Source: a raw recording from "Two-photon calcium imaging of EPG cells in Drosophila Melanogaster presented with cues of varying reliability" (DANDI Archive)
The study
The authors image EPG neurons, the head-direction (compass) cells of the Drosophila central complex, while flies receive direction cues (a bright stripe and/or wind) of varying reliability. They ask how cue reliability shapes the head-direction signal and how cues are combined and learned.

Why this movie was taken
It is one of many recordings and was not chosen for what it shows. A head-fixed adult female (60D05/GCaMP7f) walks on an air-supported ball with a bright stripe in closed loop. Until 19.8 s the gain is inverted (the stripe moves the wrong way when the fly turns; end of an 800 s block), then normal to the end. The protocerebral bridge runs across the frame; each half maps the full circle of directions. GCaMP7f brightens with calcium. Top: fluorescence, mean of 12 planes. Bottom: rise above each pixel's 20th percentile in this clip, more smoothed; leftover brain movement also shows there. 183 frames, 0 to 59.46 s, about 0.33 s apart, each averaging three volumes. Rigid in-plane motion correction; no bleaching correction; depth is lost. Scale not recorded; rotated 90 degrees, possibly mirrored. The stripe and fly are not visible; heading was recorded separately.

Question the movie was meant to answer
Where along the bridge is EPG activity, and how do its position and strength relate to the fly's turning under each gain?

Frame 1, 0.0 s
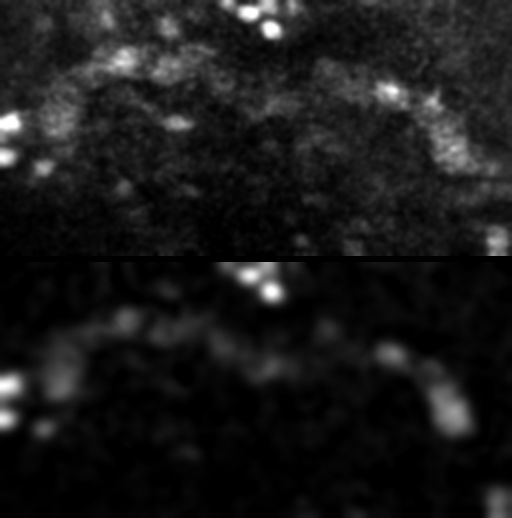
EPG neurons carry the fly's sense of heading. From other work, each EPG neuron receives input in one wedge of the ring-shaped ellipsoid body and sends an axon to one glomerulus of the protocerebral bridge. Local excitation and broad inhibition sustain a single bump of activity on the ring, which appears as one peak in each half of the bridge. Turning signals rotate the bump, and visual inputs from ring neurons anchor it to landmarks through plastic synapses. Inverted gain sets these two inputs against each other: self-motion says one thing, the stripe another. The return to normal gain at 19.8 s tests how the compass handles the reversal.

At this moment, still under inverted gain, EPG axons at the lateral end of one half of the bridge are the most active, with a smaller patch nearer the middle of that half. The opposite half shows weaker, spread-out calcium at its lateral limb and toward the midline. Because each half wraps around the full circle, its two ends represent neighbouring directions, so this could be one broad bump, though the extra patch fits less neatly. The compact, very bright spots outside the arch are probably labelled cell bodies, not part of the bump. One frame cannot reveal turning.

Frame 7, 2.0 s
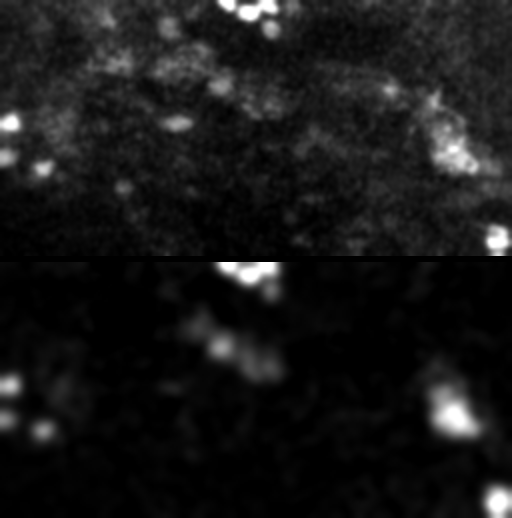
The EPG bump swings one way and then back within about two seconds, and its activity becomes more concentrated. Calcium first gathers at the strong lateral end, then falls there by 1.0 s as the opposite lateral end and a patch near the midline brighten. By 1.3 to 1.6 s the first lateral end is active again, and activity in the other half has moved back outward from the midline. By 2.0 s two main peaks remain, one lateral and one medial in the opposite half.

This fits one compass bump shifting the same way along both halves and wrapping at their ends, so the apparent jump between sides is probably a modest rotation. The fly probably turned and turned back, with shift neurons driving the bump, although stripe motion could contribute. Heading is not shown, so neither can be confirmed.

The extra patch noted at 0.0 s faded quickly, so it was probably residual calcium trailing a moving bump.

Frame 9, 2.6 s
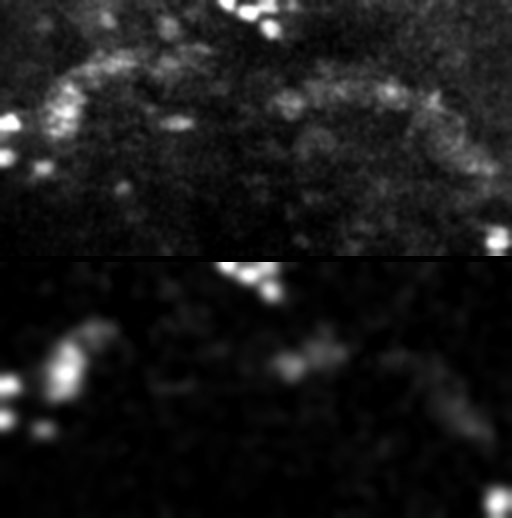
The compass bump rotates again, quickly, so that within about 0.6 s the two peaks trade places. EPG activity that sat at one lateral end and near the midline of the opposite half now sits at the other lateral end, where it is strongest, and just across the midline. The peaks keep about half a bridge between them, as expected for two copies of one bump.

At 2.3 s the calcium is less peaked and spread along both halves, including mid-arch glomeruli. Two routes are therefore possible: a step of roughly 90 degrees through the wrap, or a sweep of about 270 degrees through mid-arch. The separately recorded heading, sampled every 1.5 s, favours the short step, since the fly turned only about 70 degrees between 1.5 and 3.0 s. The mid-arch signal may then be a brief excursion or broadening of the bump, blurred by averaging three volumes and slow GCaMP decay. The faint signal left at the old lateral end is probably residual calcium. A fast turn is the likely trigger, but under inverted gain the fly's self-motion and the stripe push the bump in opposite directions, so which of them moved it is open.

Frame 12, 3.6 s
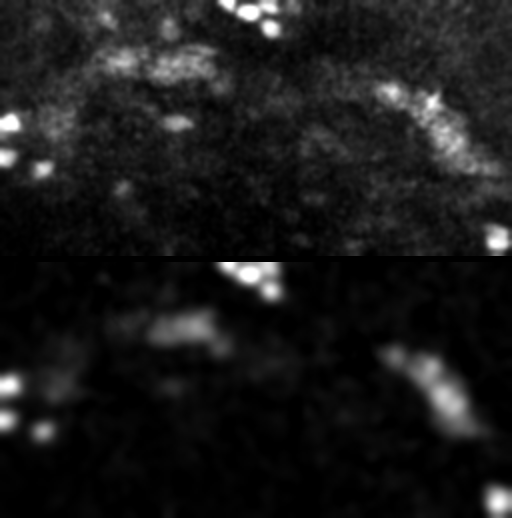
The EPG bump turns round and rotates back through the wrap at the ends of each bridge half. Until 2.9 s the lateral peak tightens against its outer end while its medial partner moves toward the midline. At 3.3 s both fade as calcium appears at the opposite lateral end and across the midline. By 3.6 s activity has moved inward along that lateral limb and outward from the midline in the other half, a shift of roughly 120 degrees since 2.9 s. The stepwise order and the preserved spacing argue against a second bump simply igniting elsewhere.

Together with the step at 2.6 s, this is most simply an excursion out and back that overshoots its 2.0 s position by about a glomerulus. The recorded heading agrees: the fly reversed, turning back by about 97 degrees between 3.0 and 4.5 s, and never completed a circle. Shift neurons responding to the turn, or the inverted stripe, could carry the bump. The weaker, scattered activity at 3.3 s probably mixes fading calcium with newly recruited neurons during fast movement, rather than a true loss of the heading signal.

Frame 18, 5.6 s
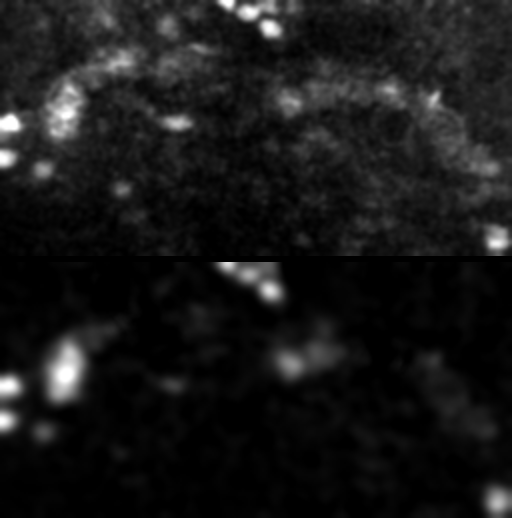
The compass holds a heading for about a second, then shifts it rapidly. From 3.6 to 4.6 s the EPG bump moves by less than half a glomerulus, with one copy on a lateral limb and the other midway to medial in the opposite half. The fly is probably turning little, while recurrent excitation and broad inhibition sustain the bump.

At 4.9 s both copies broaden and spread toward the wrap. By 5.2 s calcium lines nearly the whole bridge, and by 5.6 s activity has settled at the opposite lateral end and just across the midline, close to its 2.6 to 2.9 s position. The recorded heading shows a turn of about 102 degrees between 4.5 and 6.0 s, in the same direction as the turn at 1.5 to 3.0 s, so the fly and the bump revisit much the same place together.

The route is still uncertain. The 4.9 s spread and the size of the turn favour the shorter way through the wrap, about 140 degrees. The mid-arch glomeruli active at 5.2 s leave a longer sweep through the arch possible, or a brief excursion that way before the bump settled. Averaged volumes and slow GCaMP decay probably explain the near-continuous signal, rather than a lost heading.

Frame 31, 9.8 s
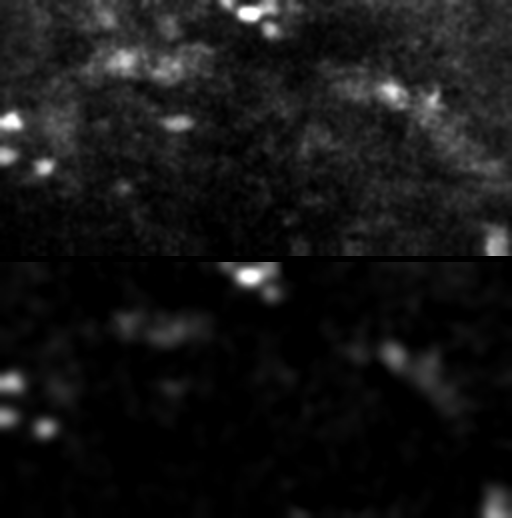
The compass makes one more fast excursion, then settles for over two seconds while its activity wanes. At 6.2 s EPG calcium spans most of both bridge halves and is strongest at the lateral end opposite the 5.6 s peak. By 6.9 s it is back as two compact peaks, slightly closer to the original lateral end and the midline. A quick excursion and return is likelier than a complete rotation, because the recorded heading changed by only about 13 degrees between 6.0 and 7.5 s.

From 7.2 to 9.1 s the bump stays in place but loses about half its calcium. The recorded heading is the same at 7.5 and 9.0 s, so the fly was probably not turning, and recurrent excitation could hold the heading while drive falls. In other flies EPG bump strength rises with turning speed (PMC12724720, PMC5440168). Bleaching should not selectively dim the active glomeruli.

Between 9.1 and 9.8 s the dim copies leave their positions and reappear, weak and broad, around mid-arch in each half, passing through the glomeruli between. Both copies shift opposite to the 2.9 to 3.6 s rotation. A turn between heading samples could drive this, but so weak a bump might also wander, or follow the inverted stripe.

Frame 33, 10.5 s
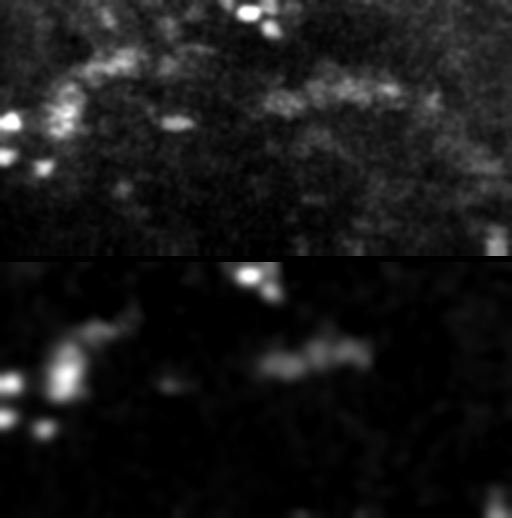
The EPG bump doubles back and regains strength. Between 9.8 and 10.5 s its two copies travel the same way along the bridge: calcium in one half spreads from mid-arch down the lateral limb, while in the other half it spreads toward the midline. Mid-arch signal is still present at 10.1 s and then fades behind the new peaks, as expected for a bump carried through neighbouring glomeruli, covering very roughly 140 degrees.

The bump ends close to where it sat at 9.1 s, so the mid-arch position at 9.8 s was the far point of a brief excursion. A weak tail in the limb being left behind fades over the same interval and is probably residual calcium.

The recorded heading is within a degree at 9.0 and 10.5 s. The fly therefore either turned out and back between those samples, with opposing shift neurons pushing the bump each way, or the weakened bump moved without a net turn. Renewed movement could explain the brightening, since in other work EPG activity rises with turning (PMC5440168). The lateral copy is brighter and more compact than its medial partner, possibly from unequal labelling or imaging rather than a difference in encoded heading.

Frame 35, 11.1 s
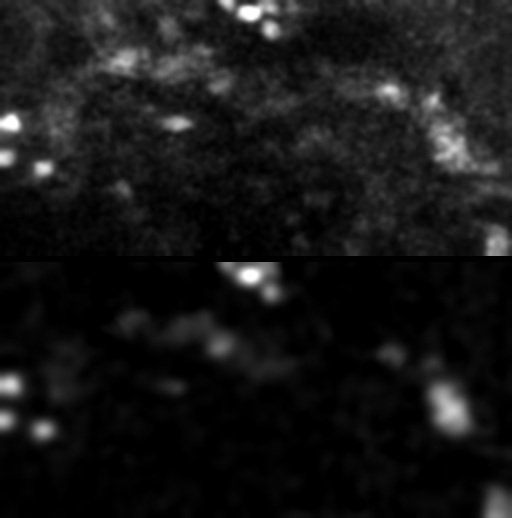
The compass reverses and swings back quickly through both halves of the bridge. At 10.5 s the EPG copies sat on one lateral limb and in the medial to middle part of the opposite half. By 10.8 s the lateral copy has weakened while mid-arch glomeruli of that half brighten, and the other copy has moved outward from the midline. By 11.1 s the first copy is weak and medial, and its partner is strong and compact on the opposite lateral limb.

This matching, stepwise shift through mid-arch favours a rotation of very roughly half a circle or more, opposite to the 9.8 to 10.5 s movement, over a shorter route through the wrap. A medial patch lingering at 10.8 s leaves some doubt, but is probably residual calcium. The dimmer, spread signal then probably reflects activity divided among glomeruli during fast movement, with averaging adding blur.

A sharp counter-turn engaging the opposite shift neurons is the likely driver; the inverted stripe could contribute.

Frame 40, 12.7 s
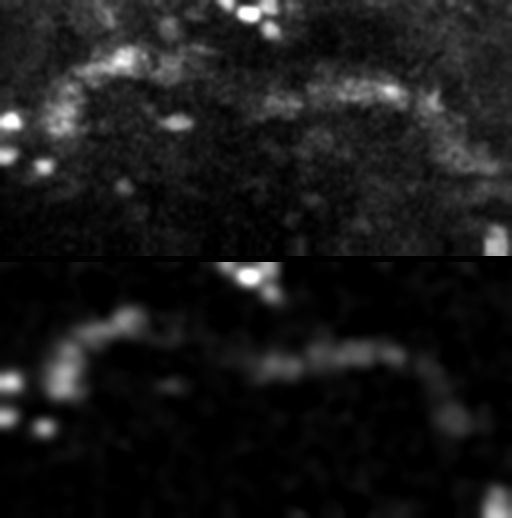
The compass swings back the way it came, then begins to spread inward again. Until 11.4 s the EPG bump holds and strengthens on one lateral limb, with a weak partner near the midline in the other half. At 11.8 s the lateral copy extends inward to mid-arch as its partner moves outward. By 12.1 s the peaks sit at the opposite lateral end and just beside the midline, near their 10.5 s position. The matching shifts favour a sweep through mid-arch, though patches already present at both destinations at 11.8 s leave the wrap route possible.

From 12.1 to 12.7 s both copies broaden, inward from the lateral end and outward from the midline, which suggests a slower start back the other way. The recorded heading differs by only 3 degrees between 10.5 and 12.0 s, so this second large excursion again ends where it began with the fly facing almost the same way. Brief opposing turns between samples, engaging opposite shift neurons, could drive it; so could a bump pulled between self-motion and the inverted stripe. The faint signal on the abandoned limb persists without clearly fading, so it may be the bump's edge reaching across the wrap rather than only residual calcium.

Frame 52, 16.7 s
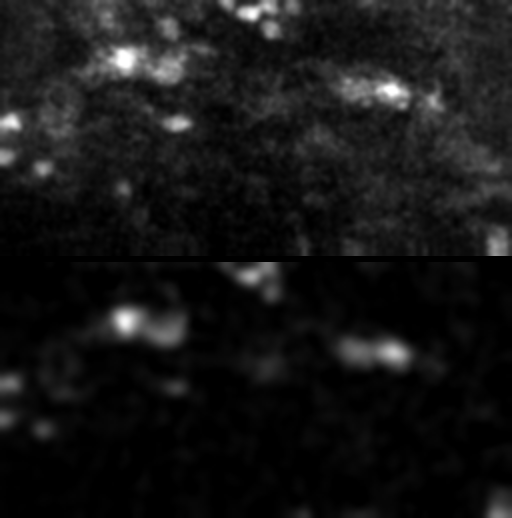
The compass moves on in the direction the last note suggested, with one brief reversal, then locks onto a heading. By 13.4 s the EPG bump has tightened and moved off the wrap, inward along one lateral limb and outward from the midline in the opposite half. At 14.0 s both copies slip back. By 14.7 s they have moved forward again to around mid-arch, leaving weak calcium behind that has mostly faded by 15.4 s. Both copies reverse together, so this was a real back-and-forth of the bump.

The turns behind it were not small. The recorded heading swings about 83 degrees one way from 12.0 to 13.5 s and 104 degrees back by 15.0 s, yet the bump ends both swings further along in the same direction. In the earlier large turns the bump went one way for one turn direction; here it goes the other. Under inverted gain self-motion and stripe demand opposite movements, so control of the bump has probably passed from one to the other, although heading is sampled only every 1.5 s.

From 15.4 to 16.7 s the bump barely moves and is concentrated in about two neighbouring glomeruli per half, while the heading changes by only about 13 degrees between 15.0 and 16.5 s. Unlike the hold at 6.9 to 9.1 s, activity does not wane, so a steady heading need not mean a weak one.

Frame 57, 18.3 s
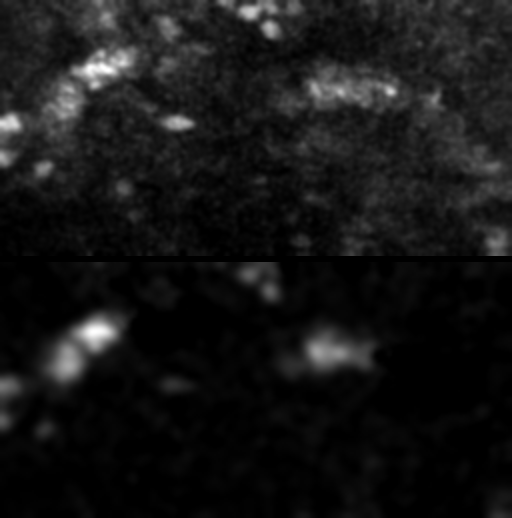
The compass leaves its held heading in one quick step, then inches further the same way. The EPG bump stays put until 17.0 s. By 17.3 s its innermost glomerulus in one half has dimmed sharply while calcium extends outward along that lateral limb, and the other copy spreads toward the midline. These matched shifts through neighbouring glomeruli mean a rotation of roughly one glomerulus, or about an eighth of the circle.

The leading edge then retreats: the outer limb and the faint medial patch in the other half both dim by 17.6 to 18.0 s, and both strengthen again at 18.3 s as the trailing edges fade. Averaging could broaden the bump during the step, but a leading edge that recedes in both halves suggests a slight overshoot and return.

The recorded heading turns by about 86 degrees between 16.5 and 18.0 s, so the step follows a substantial turn, probably through shift neurons. The bump moves in the same sense relative to the turn as it did after 13.5 s. The still-inverted stripe would be moving the other way, and could have limited the shift or produced the pullback.

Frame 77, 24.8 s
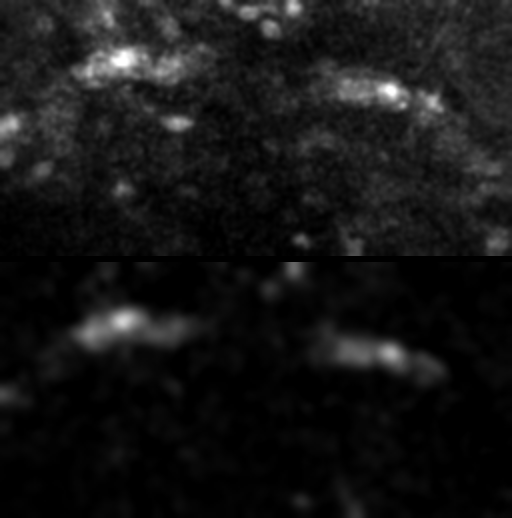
The compass goes through the switch to normal gain without a jump, then rocks by about one glomerulus before starting a larger rotation. The EPG bump is steady from 18.3 to 19.3 s. By 20.6 s, just after the switch, the outer glomerulus on its lateral limb dims, the inner neighbour that had faded by 18.3 s lights up, and the other copy moves away from the midline. Both copies are back by 21.2 to 21.6 s and hold to 22.5 s with small wavers. The same shift recurs at 23.8 s and continues by 24.8 s, when activity reaches further inward in one half and further outward in the other.

Small opposing turns probably drive the rocking. Its size matches shifts before the switch, so it is not clear evidence of a gain effect. The offset between bump and recorded heading stays within about 30 degrees from 18.0 to 24.0 s, so the compass keeps its alignment when the stripe reverses its rule. Self-motion and stripe should now agree; synapses altered by 800 s of inversion could still pull the bump off course, but no lasting pull shows here.

By 24.8 s each copy spans about two to three glomeruli with a lower peak, probably because the bump is moving during averaging, though real broadening is possible.

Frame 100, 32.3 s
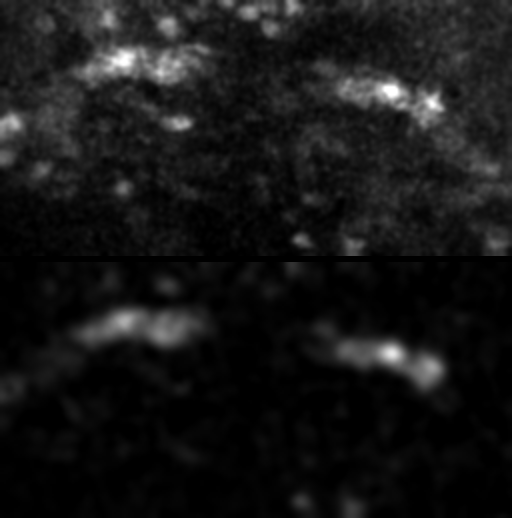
The compass rocks around one heading, with its widest swing near the end. The EPG bump slips back at 25.5 s and is again near its 24.8 s position at 26.1 s, then moves back by 27.4 s: one copy loses its medial glomerulus and tightens outward, while the other loses its lateral glomerulus. By 28.7 s the first copy has recruited the next glomerulus down its lateral limb. Both copies partly return by 29.7 s, then slip furthest back at 30.4 s, when the first copy sits well down its lateral limb and the other close to the midline. They swing forward through 31.0 s to just past their 24.8 s position by 32.3 s.

The last swing covers about 100 degrees, a little over two glomeruli, and preserves the spacing, so the whole bump moves. Alternating turns engaging opposite shift neurons are the likely driver. The recorded heading changes little from 25.5 to 30.0 s, when sampling every 1.5 s would miss quick rocking, and then turns by about 41 degrees by 31.5 s. With normal gain, stripe input should now reinforce self-motion, but the rocking began under inversion and is not evidence of relearning.

Each copy is similarly broad at 24.8, 26.1 and 32.3 s. Motion blur alone now seems less likely; the bump may be straddling columns or be truly broader.

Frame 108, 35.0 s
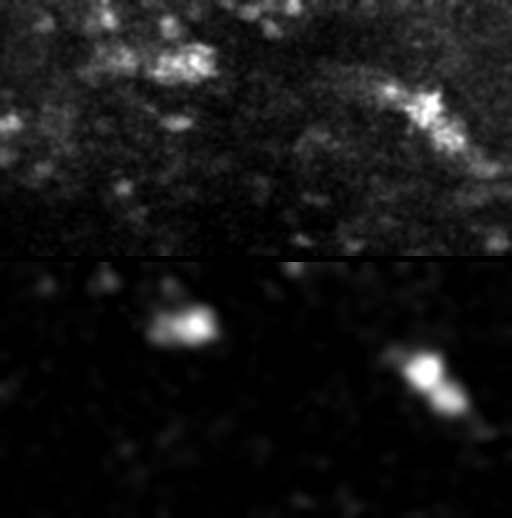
The compass falls back slightly, then resumes its rotation in the same direction and sharpens into a stronger, narrower bump. The EPG bump slips back by less than a glomerulus to 33.0 s and recovers by 33.3 s. From 33.7 s one copy travels outward down its lateral limb while the other moves toward the midline, as they did from 31.0 to 32.3 s. Leading glomeruli brighten as trailing ones fade, so the whole bump rotates by one and a half to two glomeruli. The recorded heading turns by about 48 degrees between 33.0 and 34.5 s, so the same set of shift neurons is probably engaged again.

Each copy still spans nearly three glomeruli around 33 s, which strengthens the case that the earlier breadth was not just motion blur. By 35.0 s activity is concentrated in about two glomeruli per half, with higher peaks in both. Stronger local excitation and the broad inhibition it recruits could suppress the trailing flank. Faster movement or better agreement between stripe and self-motion could supply that drive, but similar narrow bumps occurred under inverted gain, so the sharpening is not evidence of relearning.

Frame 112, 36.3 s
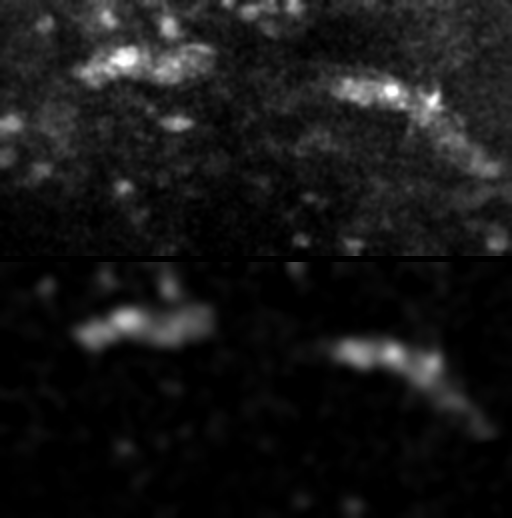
The compass gives up its sharp bump and rotates back the other way, slowly at first and then quickly. The EPG bump holds until 35.3 s. By 35.6 s the next glomerulus inward on one limb brightens, and by 35.9 s the opposite copy has gained its next glomerulus outward while trailing glomeruli fade. The largest step comes by 36.3 s, when activity reaches well toward the midline in one half and down the lateral limb in the other, a shift of roughly one to two glomeruli.

A turn that speeds up, engaging the shift neurons opposed to those of the last swing, is the likely driver, with the normal-gain stripe now probably reinforcing it.

Each copy now spans three or more glomeruli with a lower peak. Dim tails behind both copies suggest residual calcium and averaging during fast movement. However, faint brightening at the outer lateral end at 35.6 s, behind the bump, hints that its flanks also loosened slightly before the main step.

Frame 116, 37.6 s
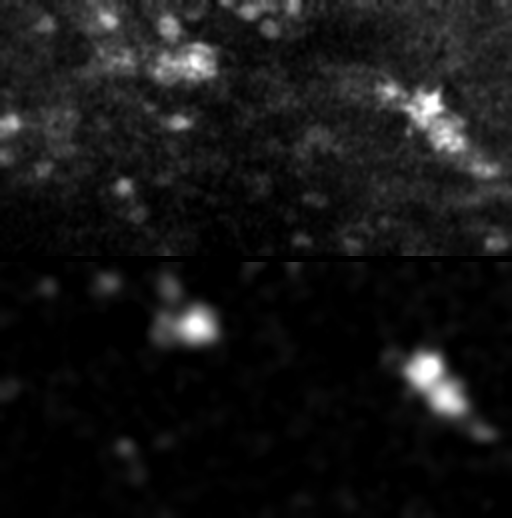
The compass lingers in a broad, weak state, then rotates back and snaps into a strong, narrow bump. From 36.3 to 36.6 s the EPG bump barely moves and dims slightly, yet each copy still spans three or more glomeruli, so motion blur alone no longer explains the breadth I noted at 36.3 s.

At 36.9 s faint calcium extends further in the old direction, into one lateral limb and toward the midline of the other half, even as the second copy's peak shifts outward. This could be a brief overshoot averaged with the start of the return, or a bump loosely held by weak inhibition.

By 37.2 s the trailing flanks have collapsed and both copies have moved one to two glomeruli, roughly to the 35.0 s heading. They brighten further in place by 37.6 s. A counter-turn probably engaged the opposing shift neurons, and the stronger local excitation probably recruited inhibition that silenced the flanks. The stripe could reinforce this return, but nothing here isolates its contribution.

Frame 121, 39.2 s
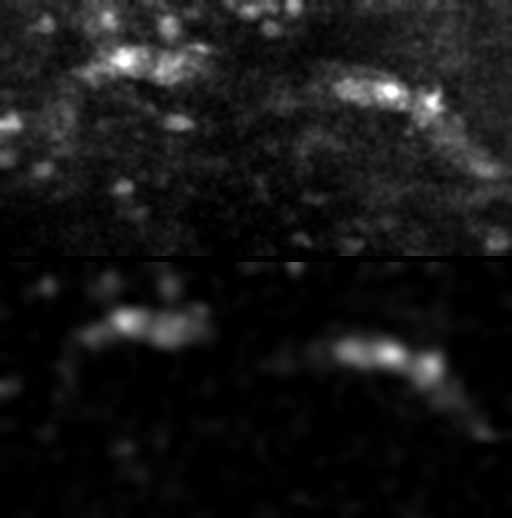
The compass rotates back toward its 36.3 s heading and broadens again as it goes. The EPG bump holds until 37.9 s, except that the outer of its two main lateral-limb glomeruli starts to fade. By 38.2 s one copy recruits the next glomerulus toward the midline and the other the next one outward. Both extend further by 38.6 s, nearly pause, then advance again by 39.2 s, a shift of roughly one to two glomeruli. A slow turn engaging the opposing shift neurons is the likely driver.

The former peak on the lateral limb stays bright for about a second after the leading glomeruli light up, longer than residual GCaMP signal or averaging should easily explain, so EPG neurons there are probably still firing.

Since normal gain began, broad, weaker bumps have recurred near this heading and sharp ones near the 35.0 s heading. Width may therefore partly depend on heading, perhaps through uneven stripe input or altered ring-neuron synapses, although differences in fly movement could also explain it.

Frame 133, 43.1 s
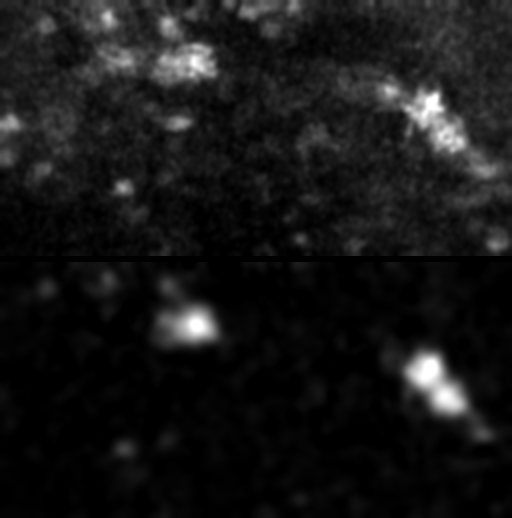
The compass rocks around its broad-bump heading, then snaps back to a strong, narrow bump. From 39.2 to 41.2 s the EPG bump slides by about one glomerulus, outward down one lateral limb and toward the midline in the opposite half, tightening somewhat as it goes. It reverses by 41.8 s, and by 42.5 s it is displaced the other way, flat and weak across three or more glomeruli. By 43.1 s both copies have jumped back roughly two glomeruli, brightened sharply and lost their trailing flanks.

Slow opposing turns followed by a faster one, engaging opposite shift neurons, probably drive this. Strong local excitation in the final state probably recruits inhibition that silences the flanks.

Width and strength again follow heading, with an intermediate state at 41.2 s, which supports the idea raised at 39.2 s. However, sharpening also accompanies rotation in this one direction, so turn speed or direction could explain it equally well without measured heading.

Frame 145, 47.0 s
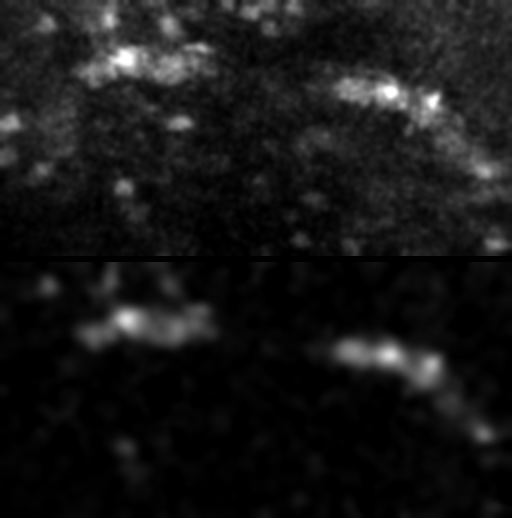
The compass holds its sharp heading for about a second, then rocks twice between it and the broad-bump heading. The EPG bump stays strong and narrow to 43.8 s and edges outward along its lateral limb by 44.4 s, while the other copy extends slightly toward the midline. By 45.1 s both copies have reversed, dimmed and spread. They go further by 45.7 s, partly return and sharpen by 46.4 s, then swing back by 47.0 s to span about three glomeruli with low peaks. Alternating turns engaging opposite shift neurons are the likely driver.

The bump stayed narrow while nearly still, so sharpness does not require ongoing bump rotation. This favours dependence on heading over turn speed, although forward walking, unseen here, could still set bump strength.

Calcium at the outermost tip of the lateral limb, already faintly present, nearly doubles between 43.4 and 44.8 s and then persists, dimmer, as the bump moves away. Residual GCaMP signal should not last that long. In the connectome the outermost bridge glomerulus receives EPGt rather than ordinary EPG axons (PMC9477501), so the tip may belong to such cells if this line labels them; EPG axons released from inhibition are another possibility.

